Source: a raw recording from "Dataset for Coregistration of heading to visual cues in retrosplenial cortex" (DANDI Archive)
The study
The authors ask how retrosplenial cortex aligns the sense of heading with visual landmarks. Awake mice are head-fixed under a two-photon microscope in an air-floated circular chamber with cues on its wall. A motor turns the chamber and the mouse walks along with the floor, so its heading relative to the cues changed while its head stayed still.

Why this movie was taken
It is one of many sessions made to relate calcium activity to heading under different cue arrangements; here identical cues are on opposite walls. Female mouse SKKS090 (TITL-GCaMP6s, Slc17a7-Cre) expresses GCaMP6s in excitatory neurons, brighter when a neuron fires; cell bodies and neuropil are imaged. One grayscale fluorescence panel, 1.82 µm per pixel. The clip is an excerpt of 180 frames, 0 to 53.7 s, about 0.3 s apart, each averaging 3 raw frames, binned 2x2, lightly smoothed, fixed contrast; motion and bleaching uncorrected. Chamber still 0.0 to 3.8 s, then turning at about 19 degrees/s to the end; full turns completed at 23.1 and 42.1 s. Starting heading -85 degrees. Whether lights were on is not recorded. Averaging hides fast events, and the clip holds just over two and a half turns.

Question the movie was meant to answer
Does the fluorescence of individual cells or neuropil change with chamber movement or heading, and if so, when and where?

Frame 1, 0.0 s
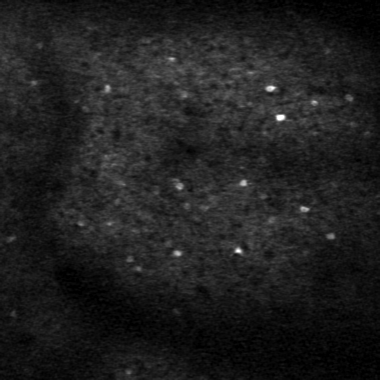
Excitatory neurons of the retrosplenial cortex, the subject here, are thought to combine an internal sense of heading, updated by self-motion and vestibular signals, with visual landmarks. Calcium enters a neuron through voltage-gated channels when it fires, and GCaMP6s binds it and brightens, fading over a second or more, so each soma reports recent spiking in smoothed form. The neuropil sums dendrites and axons of many labelled cells. Because identical cues face each other, a cell following visual scenery could respond twice per turn, whereas a cell holding a single heading should respond once. Rotation also brings walking and arousal, which could raise activity without any heading tuning.

The chamber is still now, with heading at -85 degrees, and the network appears sparsely active: about a dozen somata stand well above a dim, grainy neuropil, two neighbouring cells most strongly. One frame cannot tell whether these cells are firing or simply hold more indicator or resting calcium. Small dark spots in the neuropil are probably nuclei or somata with little indicator signal, and the broad dark bands are probably shadows of overlying blood vessels, where weak signal should not be read as neural silence. This stationary period is the baseline for the turn.

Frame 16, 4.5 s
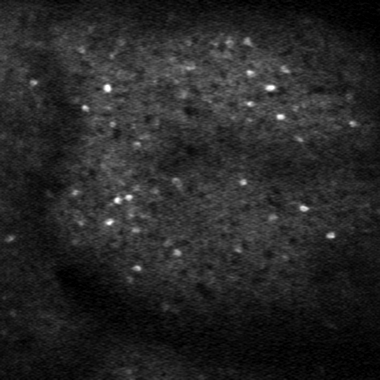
The excitatory network was already reshuffling its activity before the chamber moved, and its largest shared rise so far comes 0.6 s into the turn. While heading was fixed, a soma in the upper middle brightened by 1.5 s and then faded, and several cells near the left vessel shadow had brightened by 3.0 s. A bright lower soma dimmed over the same period, so its initial brightness was at least partly recent firing rather than just high indicator content. Neuropil across the field also brightened briefly near 1.5 and 3.0 s, probably as many axons and dendrites took up calcium together. None of this can reflect a heading change; spontaneous activity, arousal or self-initiated movement could drive it.

At 4.5 s, about 13 degrees into the turn, neuropil stands about a fifth above its level in the still period. Many somata rise with it: a neighbour appears beside an active left-hand cell, a lower-middle cell recovers and a small group lights up along the top edge. An upper-left soma had been strengthening since 3.0 s. In mouse retrosplenial cortex most neurons encode angular head velocity, mainly through vestibular input (PMC8823706), so rotation could recruit them; visual motion, walking or startle could too. The rise also falls on the 1.5 s spacing of the earlier neuropil events, and the tissue jumps about 2 µm at that moment, so a single onset does not prove a response to movement. Heading tuning cannot be judged yet.

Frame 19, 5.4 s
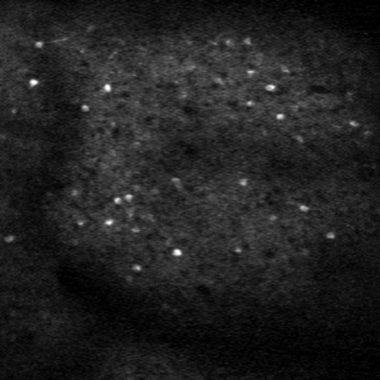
As the turn reaches about 30 degrees, the shared burst at turn onset dies away while a few excitatory neurons carry on rising. Beyond the left vessel shadow, one soma brightens sharply by 4.8 s, and another that was not visible at 4.5 s emerges and strengthens together with a thin process beside it, probably its dendrite or axon. A lower-middle soma brightens from 4.5 to 5.1 s and stays bright. Such rises over a few frames fit GCaMP6s summing a burst of spikes.

Meanwhile the top-edge group and several right-hand and left-hand somata fade, and the neuropil falls back to its level in the still period by 5.4 s. Recruitment at turn onset is therefore probably subsiding, with indicator decay stretching its end. The tissue jumped at 4.5 s but holds its position afterwards, so the later rises and the fading are more simply read as calcium changes than as a further change of focus. Any heading preference needs a repeat on later turns.

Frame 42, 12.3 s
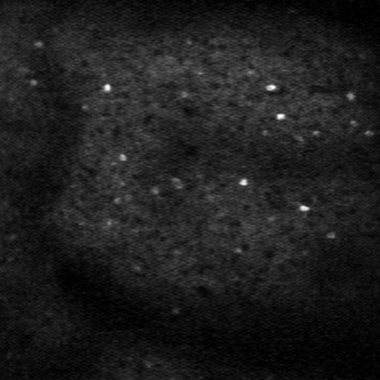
The active set of excitatory neurons is largely replaced as the turn goes from about 30 to 160 degrees. The lower-middle soma and the left-hand cluster fade over several seconds, longer than one brief burst would leave, so firing probably tapered. One cell of the left pair brightens again at about 7 s before fading. The top-edge group and the process beyond the vessel shadow also drop out.

Other cells take over: a right-hand soma strengthens by 9.0 s, a centre-right soma rises from 9.3 s (about 103 degrees) and peaks near 11.1 s (about 135 degrees), and a left-of-centre soma appears at 11.1 s. Three bright upper cells dim until about 9.0 s and then recover. After its peak at turn onset, the neuropil sinks to its lowest level of the recording so far, about a tenth below the still period near 9 s, and its brief shared rises are weak until about 11 s. So a quieter, perhaps adapted, network follows onset; lower arousal or slight focal drift could also contribute. Opposite changes among cells make bleaching or one uniform gain change insufficient.

This sequence could reflect heading, visual scenery or elapsed time. If opposite cues drive the lower-middle cell, it should brighten again near 14.6 s.

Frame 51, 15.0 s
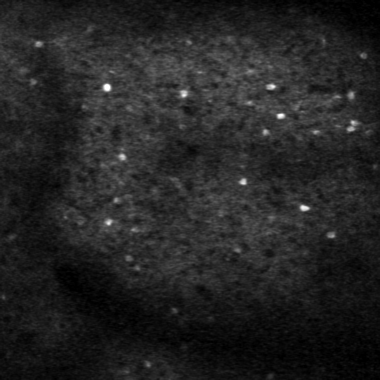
The excitatory network keeps changing its active set as the turn passes the half-way point (about 160 to 215 degrees). A lower-left soma strengthens by 13.8 s and stays bright, fitting sustained firing, while faint somata near the centre fade. The centre-right soma and one of the bright upper-right cells dim, probably as firing falls and GCaMP6s decays.

The upper-middle soma steps up at 12.9 s and again at 15.0 s. At both moments the neuropil brightens across the whole field within one or two frames, by about a fifth, and several right-hand cells rise too; after the first rise the signal falls back within about a second. The tissue barely moves and its fine texture brightens in proportion rather than becoming sharper, so shared calcium entry explains this better than a change of focus. Arousal, walking or an internal rhythm could drive it. The lower-left cell holds its signal through the dim spell between, making its own sustained firing more likely.

No lower-middle soma has brightened clearly by 15.0 s, so the half-turn repeat predicted earlier is not evident. One miss weakens, but does not exclude, a response to both cues; a single-heading response needs the next turn.

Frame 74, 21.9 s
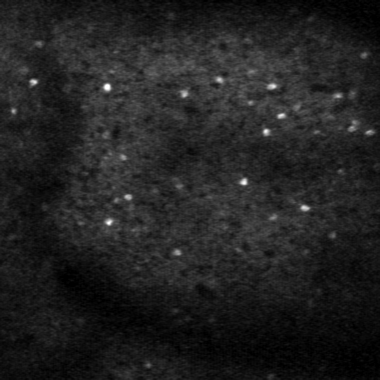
The excitatory network keeps passing activity between neurons as the turn goes from about 210 to 340 degrees. The centre-right soma steps up at 16.5 s (about 238 degrees) and holds through 20.7 s, fitting sustained firing. Its first rise began near 103 degrees, so the two onsets are about 135 degrees apart rather than a half turn, and the second has not fallen back by 21.9 s; that makes it a poor candidate for a twice-per-turn response. A central soma emerges by 18.6 s, peaks near 19.2 s and fades, as a short burst would. The field-wide neuropil rises continue near 16.5, 18.0, 19.8 and 21.3 s, roughly every 1.5 to 2 s.

At 21.3 to 21.6 s the tissue moves by nearly 4 µm, so the mouse probably jolted or shifted posture. A right-hand soma is bright only in those two frames, as expected for a cell carried into focus. In contrast, an upper-middle soma, a lower-middle soma and two cells beyond the left vessel shadow rise then and stay bright at 21.9 s, when the tissue is back in place, so firing is likely. The lower-middle cell and one beyond the shadow were active just after turn onset. They may return with heading, about 45 degrees early, or respond to movement or startle on both occasions.

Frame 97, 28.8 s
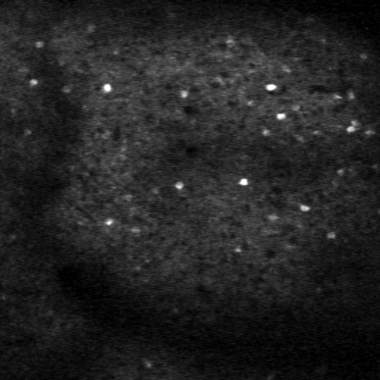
The excitatory network again exchanges its active cells as the turn passes from about 340 degrees through a full revolution to roughly 108 degrees. The upper-middle and lower-middle somata and the weaker cell beyond the vessel shadow fade by about 24.3 s, as they would when firing stops and GCaMP6s decays. If the lower-middle cell is the one active after turn onset, it is now fading at headings where it was bright before, weakening the suggested return with heading.

A central soma rises sharply between 25.2 and 26.4 s (about 40 to 63 degrees) and stays bright, fitting sustained firing. One upper-right cell strengthens, its neighbour dims and then recovers, and a third fades: opposite changes that shared gain cannot explain. The bright centre-right somata persist across more than a third of a turn, making a narrow twice-per-turn response less convincing.

The brief field-wide neuropil rises recur near 24.9, 26.7 and 28.5 s. At 28.5 to 28.8 s the upper-middle soma, several upper-right and far-right cells and a few top-edge ones rise with the neuropil while the tissue stays in place, so this is probably another shared input, with arousal or stepping possible drivers.

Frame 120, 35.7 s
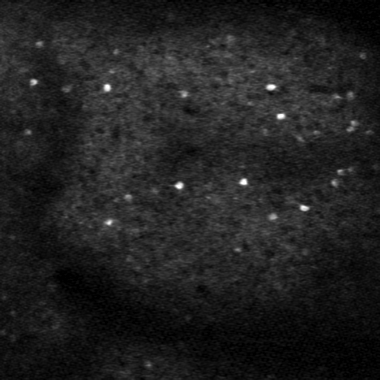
The excitatory network now combines a persistent core with a slowly changing minority of cells as heading goes from about 108 to 239 degrees. The central soma recruited last time brightens further by 30.0 s and stays bright through 35.7 s, so its elevated calcium outlasts half a turn; that argues against narrow heading tuning. The centre-right soma also holds near its maximum, with no distinct peak near 135 degrees, though fixed contrast could hide one.

The lower-left soma dims by about a quarter to 31.5 s, then recovers at 31.8 s and stays bright. If it is the cell that strengthened by 13.8 s, this falls one turn later at a similar heading. However, it never lost most of its signal between, and the recovery coincides with one of the recurring field-wide neuropil rises, which also lifts the upper-middle soma and other cells. It is therefore only a weak candidate for a once-per-turn response.

Right-hand cells exchange activity: one upper cell flares at 30.0 s and decays over about 3 s, one of the far-right pair has faded by 35.7 s, and a small group below it strengthens by then, probably reflecting separate firing changes.

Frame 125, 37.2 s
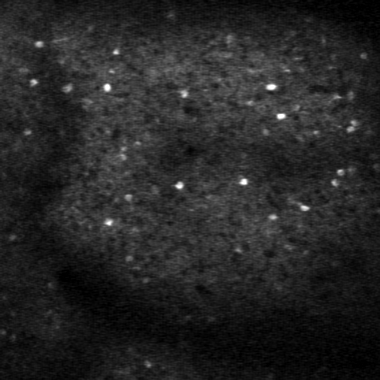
A scattered set of dim excitatory neurons brightens together late in this interval (about 239 to 267 degrees of the second turn), while most of the bright core stays bright. After a slight shared dimming at 36.3 to 36.6 s, several cells rise at 36.9 to 37.2 s: a small left-of-centre group, upper-left somata, the upper-middle soma, and one beyond the left vessel shadow with a thin process nearby.

Neuropil rises with them by about a quarter, across the whole field, within two or three frames. This is another of the shared events that recur every 1.5 to 2 s, and a brief synchronous input read out by GCaMP6s explains it best. The tissue shifts by less than 1 µm and the texture becomes brighter, not sharper, so movement through focus is a poor explanation. What drives the input, perhaps arousal or stepping, is not recorded. One cell beyond the vessel shadow and a lower-right soma dim meanwhile, so uniform gain alone is insufficient.

If the cell with the process is the one seen near 30 degrees in the first turn, its return at a very different heading argues against single-heading tuning.

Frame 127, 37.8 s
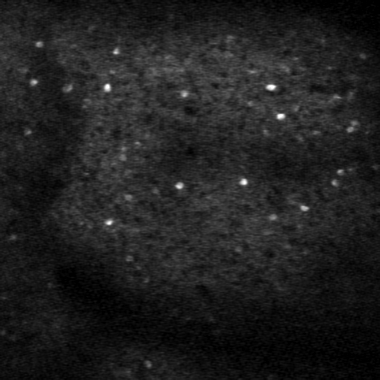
The brief shared brightening of dim excitatory neurons reverses over about 11 degrees of turning (roughly 267 to 278). The small left-of-centre group, the upper-middle soma and several right-hand cells dim together with the neuropil, partly by 37.5 s and further by 37.8 s. The process near the upper cell beyond the left vessel shadow disappears, and the one beside the lower-right soma nearly does. The central soma also weakens, while other core cells largely hold.

The neuropil loses its gain in about half a second, as it has after each earlier event of this kind. That is quick for GCaMP6s but possible after a few spikes, and the tissue keeps its position, so the input most likely just ended and calcium was cleared. A small movement locked to each event cannot be excluded. Because such events recur every 1.5 to 2 s at any heading, this one is no evidence for tuning. No new cell is clearly recruited here.

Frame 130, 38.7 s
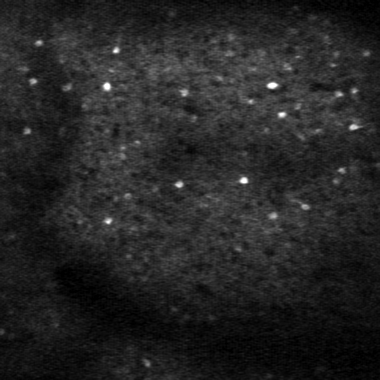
Excitatory neurons on the right side brighten together with the neuropil as the second turn goes from about 278 to 296 degrees, but brain movement probably explains much of it. Little changes until 38.1 s. By 38.4 s the far-right cells begin to strengthen, and at 38.7 s two upper-right somata and several faint cells near the top edge stand out. Meanwhile the process beside the lower-right soma returns and the cells shift together by nearly 3 µm, unlike in the shared neuropil event just before, so tissue is moving through the focal plane. The mouse may have jolted or changed posture, as it probably did near 330 degrees of the first turn.

The strongest rise is in one soma of a far-right pair, which gains a thin process while its neighbour blurs away. A burst of firing could brighten this soma and its dendrite, though a new focal plane could also expose both. The lower-right soma and one cell above it dim, so uniform gain is insufficient. The bright core largely holds. If the far-right soma stays bright once the tissue returns, firing becomes likelier; no heading response is established.

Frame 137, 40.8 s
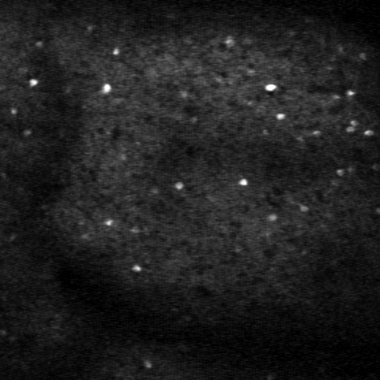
A lower soma beside the lower-left vessel shadow is the clearest sign of new firing as the second turn goes from about 296 to 336 degrees. The cell is faint at 39.3 to 39.6 s, bright by 40.2 s and still bright at 40.8 s while the neuropil dims, as GCaMP6s would report after a burst. Beyond the left shadow, one soma strengthens sharply from 39.0 s and another emerges by 39.6 s; an upper-middle cell also brightens, and the far-right pair's outer neighbour rises from 39.6 s.

A similar set rose near 330 degrees in the first turn, so these are candidates for once-per-turn responses. They return about 17.5 s later, roughly 30 degrees short of a full turn. On both occasions their rise accompanies a tissue displacement of more than 3 µm, so a response to a jolt, startle or change of posture fits equally well.

The tissue is back in place by 39.9 s. The far-right soma has lost its brightness and process by 40.2 s, so movement probably explained much of its rise at 38.7 s. The cells that remain bright after the return are more likely to have fired. The bright core persists.

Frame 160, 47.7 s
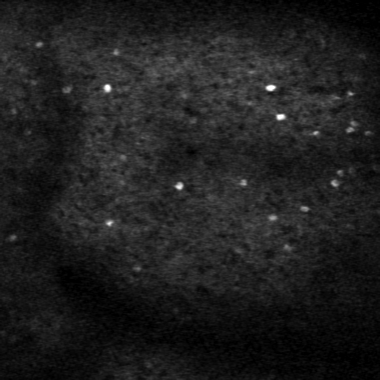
The excitatory network now loses part of its persistent core while other cells take over, as the third turn begins (about 336 to 106 degrees). The right-hand of two central somata fades steadily from about 43 s, as GCaMP6s would report if sustained firing tapered, while its left neighbour brightens by 46.2 s. Such opposite changes argue against bleaching or shared gain. In the second turn the core cells stayed bright through these headings, so the fading soma does not show a stable heading preference.

The lower soma beside the vessel shadow stays bright to about 42.5 s and then fades, while the cell beyond the left shadow is largely lost by 44.4 s. That cell, a weaker one near it and a far-right soma also faded early in the second turn, though more slowly, so they remain once-per-turn candidates. The lower soma does not join them, since it showed no comparable burst one turn earlier.

On the right, a soma and its short process flare at 43.5 s, probably a burst, then decay; another cell strengthens at 45.3 s and stays bright as the neuropil dims, favouring firing. Several cells rise with the neuropil at 45.0 and 46.5 s in further shared events, probably a common input.

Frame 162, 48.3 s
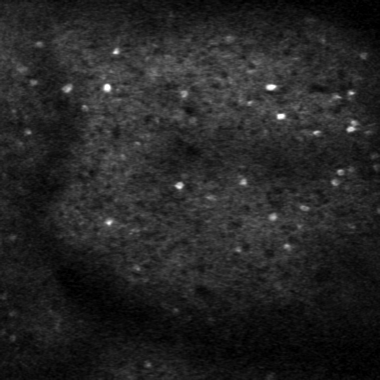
A scattered set of dim excitatory neurons brightens together as the third turn goes from about 106 to 118 degrees, in another of the field-wide events that recur every 1.5 to 2 s. A few cells rise slightly at 48.0 s, including the upper-middle soma. By 48.3 s it is stronger and is joined by upper-left cells, others along and beyond the left vessel shadow, the far-right pair and faint somata near the top and bottom edges, while neuropil rises by about a fifth.

Many of these somata, including the upper-middle, upper-left, shadow-edge and far-right ones, also rose in the event at 37.2 s, so a shared input probably recruits a preferred subset. Arousal or stepping could supply it. The tissue shifts by only about 1 µm and its fine pattern stays matched, so movement through the focal plane is unlikely to account for the rise. Two right-hand somata dim, so uniform gain is insufficient, and the brightest core cells hold.

Faint cells also brightened near 108 degrees last turn, but similar events at many other headings argue against a heading-locked response.

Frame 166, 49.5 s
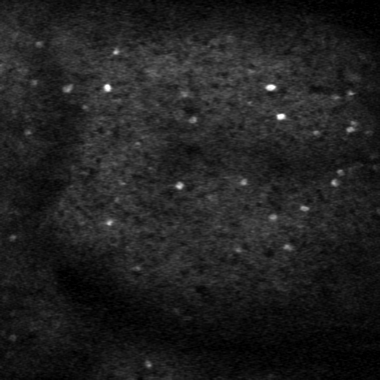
One excitatory neuron in the upper-central field probably starts to fire as the third turn goes from about 118 to 141 degrees, while the shared brightening of its dim neighbours subsides. This cell is barely visible through 48.9 s, emerges by 49.2 s and strengthens by 49.5 s as the neuropil dims and the tissue holds still, fitting GCaMP6s reporting a fresh burst. A lower-right soma also recovers by 49.2 s, and one near the bottom edge strengthens modestly.

Meanwhile the upper-middle soma, the upper-left soma, the shadow-edge soma and several right-hand cells fade over about a second, and the neuropil returns to its baseline. That pace fits calcium clearance and indicator decay after the brief common input at 48.3 s.

The brightest core cells hold, with no visible tuning. The new cell's onset is a single event, so its link to heading is untested.

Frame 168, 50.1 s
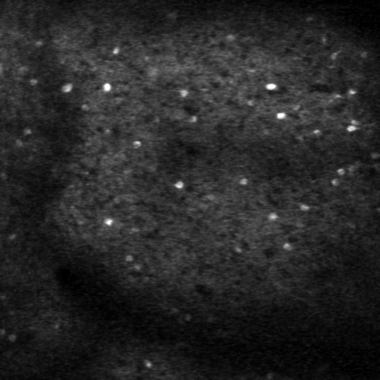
Dim excitatory neurons brighten together again as the third turn goes from about 141 to 152 degrees. A left-of-centre soma and one near the lower-left vessel shadow rise first, by 49.8 s. At 50.1 s the upper-middle soma, shadow-edge and far-right cells and faint top-edge somata join them, while neuropil across the field rises by about a quarter, one of the largest such events of the recording, and thin processes appear on the right. A renewed common input, perhaps from arousal or stepping, is the simplest reading. The tissue shifts by about 1.3 µm, so movement may help expose some faint cells and processes, but the fine neuropil pattern stays matched. Two right-hand somata dim, so uniform gain is insufficient.

This event comes 1.8 s after the last, the usual interval for this network and only about 34 degrees of turning, which further argues against heading locking. The lower-left soma also strengthens at this moment, so its rise is confounded by the shared input and adds little to its once-per-turn case. The upper-central cell does not brighten much further, leaving its suggested burst uncertain. The brightest core persists.

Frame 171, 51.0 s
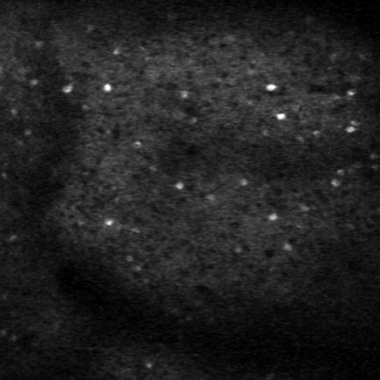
Dim excitatory neurons lose signal together as the third turn goes from about 152 to 169 degrees, ending the brightening seen at 50.1 s. The upper-left, upper-middle and left-of-centre somata fade over 50.4 to 51.0 s, as do several right-hand cells, while the neuropil dims and the thin upper-right process is lost. A decline over most of a second fits calcium clearance and GCaMP6s decay after a brief common input; the tissue settles by about 1 µm over the same time, so focus plays at most a small part.

Some cells depart from this trend. A soma beyond the left vessel shadow appears abruptly at 50.4 s and then fades slowly. It lies where a cell rose near 330 and 300 degrees of the first and second turns, so if it is the same cell, firing now near 157 degrees counts against a single preferred heading. The lower cell of a right-hand pair is brighter at 51.0 s while its upper neighbour has faded; the two do not fire in step. The lower-left soma dims only modestly and stays bright, near the headings where it strengthened earlier. The brightest upper core persists without visible tuning, though the central soma dims slightly.

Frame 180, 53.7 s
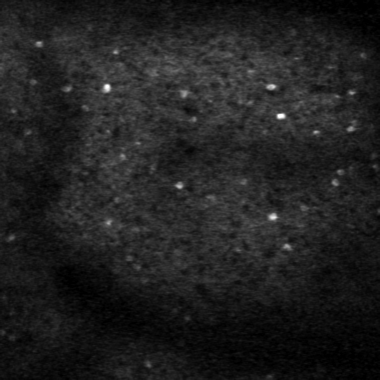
The excitatory network keeps exchanging active cells as the third turn goes from about 169 to 220 degrees, without a clear heading response. A left-of-centre soma emerges by 51.6 s while its upper neighbour fades, and a cell beyond the upper left vessel shadow is brighter by 52.8 s, despite dimmer neuropil, and stays bright, favouring new firing. The cell at the shadow's edge fades over about two seconds, a pace compatible with GCaMP6s decay after firing falls.

The shared neuropil events recur near 51.6 and 53.1 s. With the second, the central soma recovers from its dip at 52.2 s and two lower-right cells become brighter than before, while the centre-right soma stays dim. One upper-right core cell weakens while its neighbour holds, so that core is not unchanging.

The lower-left candidate is clearly weaker by 53.7 s, near headings where it stayed bright last turn, weakening its once-per-turn case. Over the whole clip, individual cells clearly change and neuropil brightens in brief field-wide events about every 1.5 to 2 s, at many headings. Two and a half turns establish no reliable once- or twice-per-turn tuning.

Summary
Excitatory retrosplenial neurons probably combine self-motion and visual input to track heading, and GCaMP6s reports their spiking in smoothed form. Activity was sparse: a few dozen somata stood above the neuropil, and the active set kept changing. Some cells changed while the chamber was still (0 to 3.8 s), so rotation was not required. At 4.5 s, just after turn onset, neuropil reached its highest level and many cells rose together; activity then sank below the still level until about 11 s, and the set was largely replaced by 12.3 s. The centre-right soma rose by 9.9 s, stayed bright through most of the second turn and had faded by 48.3 s. The central soma, nearly absent at 15.0 s, rose at 25.2 to 26.4 s and persisted to the end. Throughout, neuropil brightened across the field about every 1.5 to 2 s, by up to about a quarter, together with a recurring subset of dim cells (clearest at 15.0, 28.5, 37.2, 48.3 and 50.1 s). The tissue hardly moved in these events, so shared input explains them better than focus. Real displacements of more than 3 µm occurred at 21.3 to 21.6 and near 39 s.

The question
The movie answers this partly. Individual cells clearly changed, often in opposite directions. Neuropil fluctuated rhythmically, before and during turning and at many headings, so those events were not locked to heading. The peak at 4.5 s suggests a response to turn onset, although it fell on the rhythm and the tissue jumped about 2 µm. In four other recordings of this dataset, neuropil rose by about 33, 36 and 11% at onset in three and did not rise in one, so such a response is common but not universal. Most mouse retrosplenial neurons encode angular head velocity, mainly through vestibular input (PMC8823706), which could contribute; walking and startle are rivals. Heading tuning was not demonstrated: cells followed the turn period no better than other nearby periods, and frames at 15.0 and 53.7 s, at nearly the same heading, show different bright cells. No convincing twice-per-turn response appeared. The lower-left soma was bright at 15.0 s, but also at 37.8 and 48.3 s, and weaker at 53.7 s.

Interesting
First, the shared rhythm, about 0.6 per second, is not prominent in the four other recordings examined, which argues against a fixed equipment artefact. In mouse visual cortex, neuropil fluctuations are likewise coherent over at least 200 µm (PMC5519560). Stepping, arousal or an internal oscillation could drive it. Its fast fall leaves a small movement-locked contribution possible. Recording walking and pupil size, with a static red marker, would separate these.

Second, a few cells beyond the left vessel shadow, in the upper middle and at the far right rose together near 22 and 40 s, some of them also after turn onset. The interval was about 17.5 s, slightly less than a turn. They may follow a drifting internal heading, or the jolts that moved the tissue; one fired again at 50.4 s at another heading, so confidence in tuning is low. Many turns with movement tracking would decide.

Third, the active set drifted over tens of seconds. One lower-right soma, bright at 15.0 s, had nearly faded by 53.7 s, while a nearby cell absent at 15.0 s became bright. The upper-right pair, bright for most of the clip, each dipped to about half or less at different times, so their brightness is not just excess indicator. Slow state changes or adaptation could explain the drift; slow focal drift is the rival, although the neuropil pattern stayed well matched. Many turns, sorted by time and by heading, would test it.

